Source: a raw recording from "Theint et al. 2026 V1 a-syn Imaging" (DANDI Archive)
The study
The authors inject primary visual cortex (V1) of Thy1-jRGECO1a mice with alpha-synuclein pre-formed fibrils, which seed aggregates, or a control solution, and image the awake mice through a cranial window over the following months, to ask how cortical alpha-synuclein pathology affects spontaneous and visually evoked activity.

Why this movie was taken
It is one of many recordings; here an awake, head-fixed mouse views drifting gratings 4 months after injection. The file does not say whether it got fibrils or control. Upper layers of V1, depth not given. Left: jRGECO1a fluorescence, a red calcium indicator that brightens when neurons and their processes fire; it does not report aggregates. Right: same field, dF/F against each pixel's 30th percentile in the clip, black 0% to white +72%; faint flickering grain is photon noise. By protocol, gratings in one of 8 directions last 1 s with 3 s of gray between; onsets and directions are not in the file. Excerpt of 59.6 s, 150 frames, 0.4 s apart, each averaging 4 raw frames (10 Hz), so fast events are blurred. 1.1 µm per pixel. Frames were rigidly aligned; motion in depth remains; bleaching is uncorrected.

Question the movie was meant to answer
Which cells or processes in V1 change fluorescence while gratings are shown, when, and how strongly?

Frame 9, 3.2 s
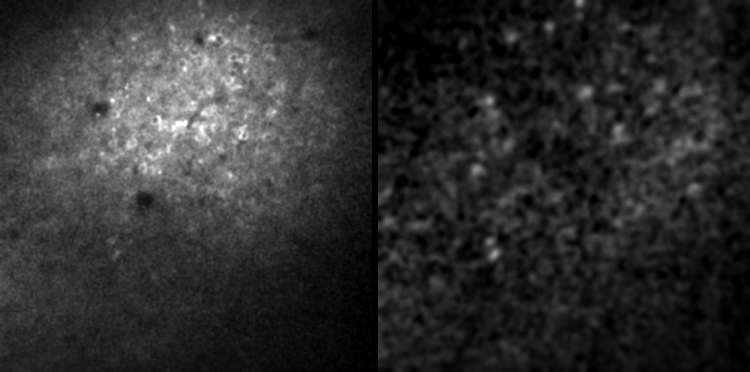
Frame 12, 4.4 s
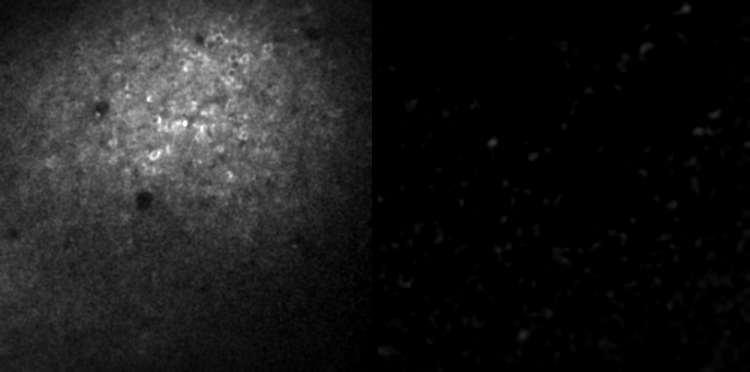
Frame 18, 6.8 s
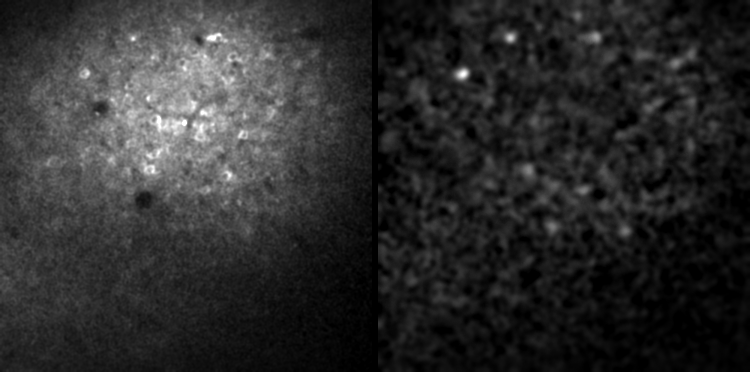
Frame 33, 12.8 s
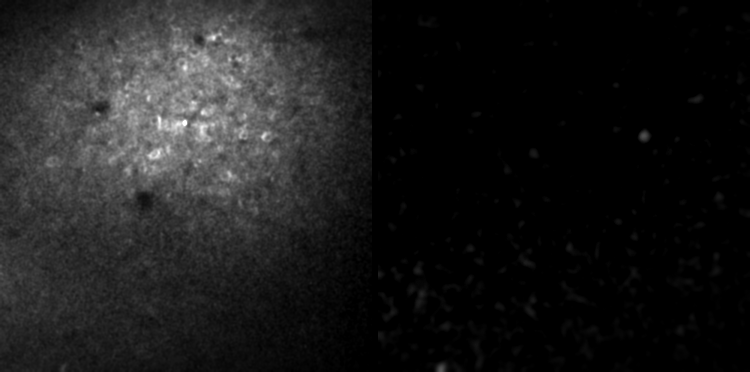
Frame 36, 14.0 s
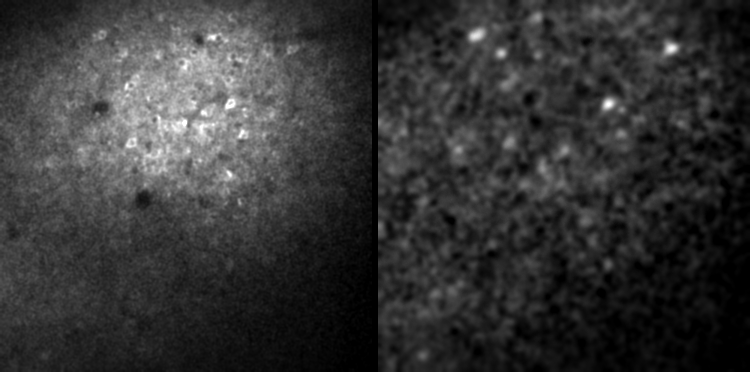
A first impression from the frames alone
Gap-active neurons fall silent when a grating probably begins and barely overlap with driven neurons. Seen: bouts of firing at 14.0-14.4, 17.6-18.8, 38.8 and 44.8-46.8 s give way within about one sample to other somata at 15.2, 19.2, 39.2 and 47.2 s, while vessels stay in place. In the notes' site analysis, sites sorted on half the cycles kept their type in the other half (39 of 40 later events of driven sites fell in the grating window, 1 of 88 for gap sites). Known: V1 contains neurons suppressed by contrast, and arousal raises spontaneous firing. Inference: near-exclusion of this degree is more than sparse, selective driving requires, because merely unresponsive cells should go on firing spontaneously during gratings. Gratings, or inhibition they recruit, probably suppress these cells. The balance of suppressed and driven cells may be a useful readout in an alpha-synuclein study, although this animal's treatment is unknown.

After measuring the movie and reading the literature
Undriven visual neurons pause after probable grating onset
In one mouse's visual cortex, 47 of 54 recorded spots that did not respond at the probable start of a moving stripe pattern began no activity in the next 0.8 seconds, about twice as many as expected by chance, a pause much like one already described in mice.

Three tests this claim most needs cannot be run: alignment to logged grating onsets, comparison with running and pupil, and fibril against control mice. One that could be run came out against generality: a second animal, mouse 408, has no pause, although the main movie thinned to the same 222 events shows it in all 60 simulations.

In the main movie the pause is clear. Brightness follows a 4-second rhythm, absent in the same mouse's black-screen movie, so it is very probably the grating cycle. Calcium events peak at 3.2 s of each cycle, then few begin for 0.8 s: 0.18-0.30 of the uniform expectation, lower than any of 3,000 surrogates, and below the gap rate in 12-14 of 14 cycles. It is not simply that some sites are driven and others indifferent. Of 54 sites with no event in the onset bin, 7 fired in the next two bins where 29.6 were expected. The first reader's named somata behaved as described: none of their 21 events began in the window.

The reader's near-exclusion also reproduces here, 50 of 51 held-out events for driven sites and 3 of 85 for gap sites, and beats surrogates that search every window. Yet other windows of this movie also give only 5.5-20%, and elsewhere the two measures part. The second field of this mouse has the pause (7 of 36 undriven sites against 17.9) but no significant gap class (p=0.41). Mouse 408 has the classes (20/21 and 1/39) but no pause. Exclusion between classes is therefore not by itself evidence of suppression.

The best reading is a stimulus-locked pause of ongoing firing at undriven sites in this mouse. The cause is untested. Gap events have no sharp OFF peak, though they rise towards mid-gap, so rebound may contribute; a faster calcium fall did not replicate. Arousal or gaze cannot be excluded. In-plane motion, depth motion, additive light, averaging and excerpting do not explain it: the pause is in both halves of the clip, and structural similarity does not drop there.

The source preprint could not be read. The nearest paper opened, PMC11015011, already describes mouse V1 neurons inactivated by gratings beside activated ones, including cells tuned to interstimulus periods. Only the setting is left as new, and the animal's treatment is unknown.

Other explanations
1. Sparse driving plus merely unresponsive cells (the reader's null): about 5% for the main movie, where 7 of 54 undriven sites fired in the two bins against 29.6 expected. For mouse 408 this null is adequate (18 of 54 against 27.2 at phase 0, 29 of 57 against 29.2 at phase 1; event counts near expectation).
2. Gap cells driven by grating offset or rebound: 10-15% as main cause, likelier as a contribution. For: rise to mid-gap. Against: 2.8 s spread, no sharp OFF peak.
3. Stimulus-locked arousal, gaze or movement lowering ongoing firing: 10-15%; not testable, no running or pupil record.
4. Artefact (screen light, in-plane or depth motion, detector refractoriness, neuropil subtraction): about 3%. Trough survives no subtraction, three coefficients, two thresholds and exposure correction; see checks for light and motion.
5. Alpha-synuclein effect: cannot tell; treatment not in the file.

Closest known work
PMC11015011 (passages opened) is nearest: two-photon imaging of layer 2/3 of mouse V1, head-fixed, drifting gratings along four orientations in both directions. Same: neurons activated ('onsemble') and inactivated ('offsemble') together; 38% of offsemble neurons are tuned to interstimulus periods, and most interstimulus-tuned neurons are shared across offsembles, which the authors suggest reflects grating-induced inhibition. Effects peak 400-450 ms after ensemble onset; calcium decays faster during the inactivating stimulus. Different: 12 mice, running measured. Left as new here: only the setting (jRGECO1a mouse from an alpha-synuclein study, treatment unknown).
PMC8643497 (opened for visual/grating/suppress): alpha-synuclein seeding and cortical dysfunction; matches only in references.
PMC7092962 (abstract only): about half of mouse V1 neurons respond to gratings, so many undriven cells are expected.
PMC10774145 (abstract only): photoactivated V1 ensembles suppress cells beyond 30 µm; a possible mechanism.

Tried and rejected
Matching fields across this mouse's movies: failed, correlation peaks 0.09-0.10. Decay as evidence of active inhibition: not replicated, confounded. Split-half counts as stand-alone proof: shifted windows are also low, and results disagree with the trough in the second field and in mouse 408. Sharp OFF responses, additive light leak, in-plane and depth motion, refractoriness: not supported. Suppressed-by-contrast literature: one search returned nothing opened, then no searches remained. Not run, no data: alignment to logged onsets, running, pupil, fibril versus control. Averaging and excerpting: 4-frame averaging blurs timing to 0.4 s and cannot empty bins; no projection, single plane; trough in both halves of the 15-cycle excerpt. The 0.4 s sampling fits the 4 s cycle exactly, but so it does in the black-screen movie, which has no trough.

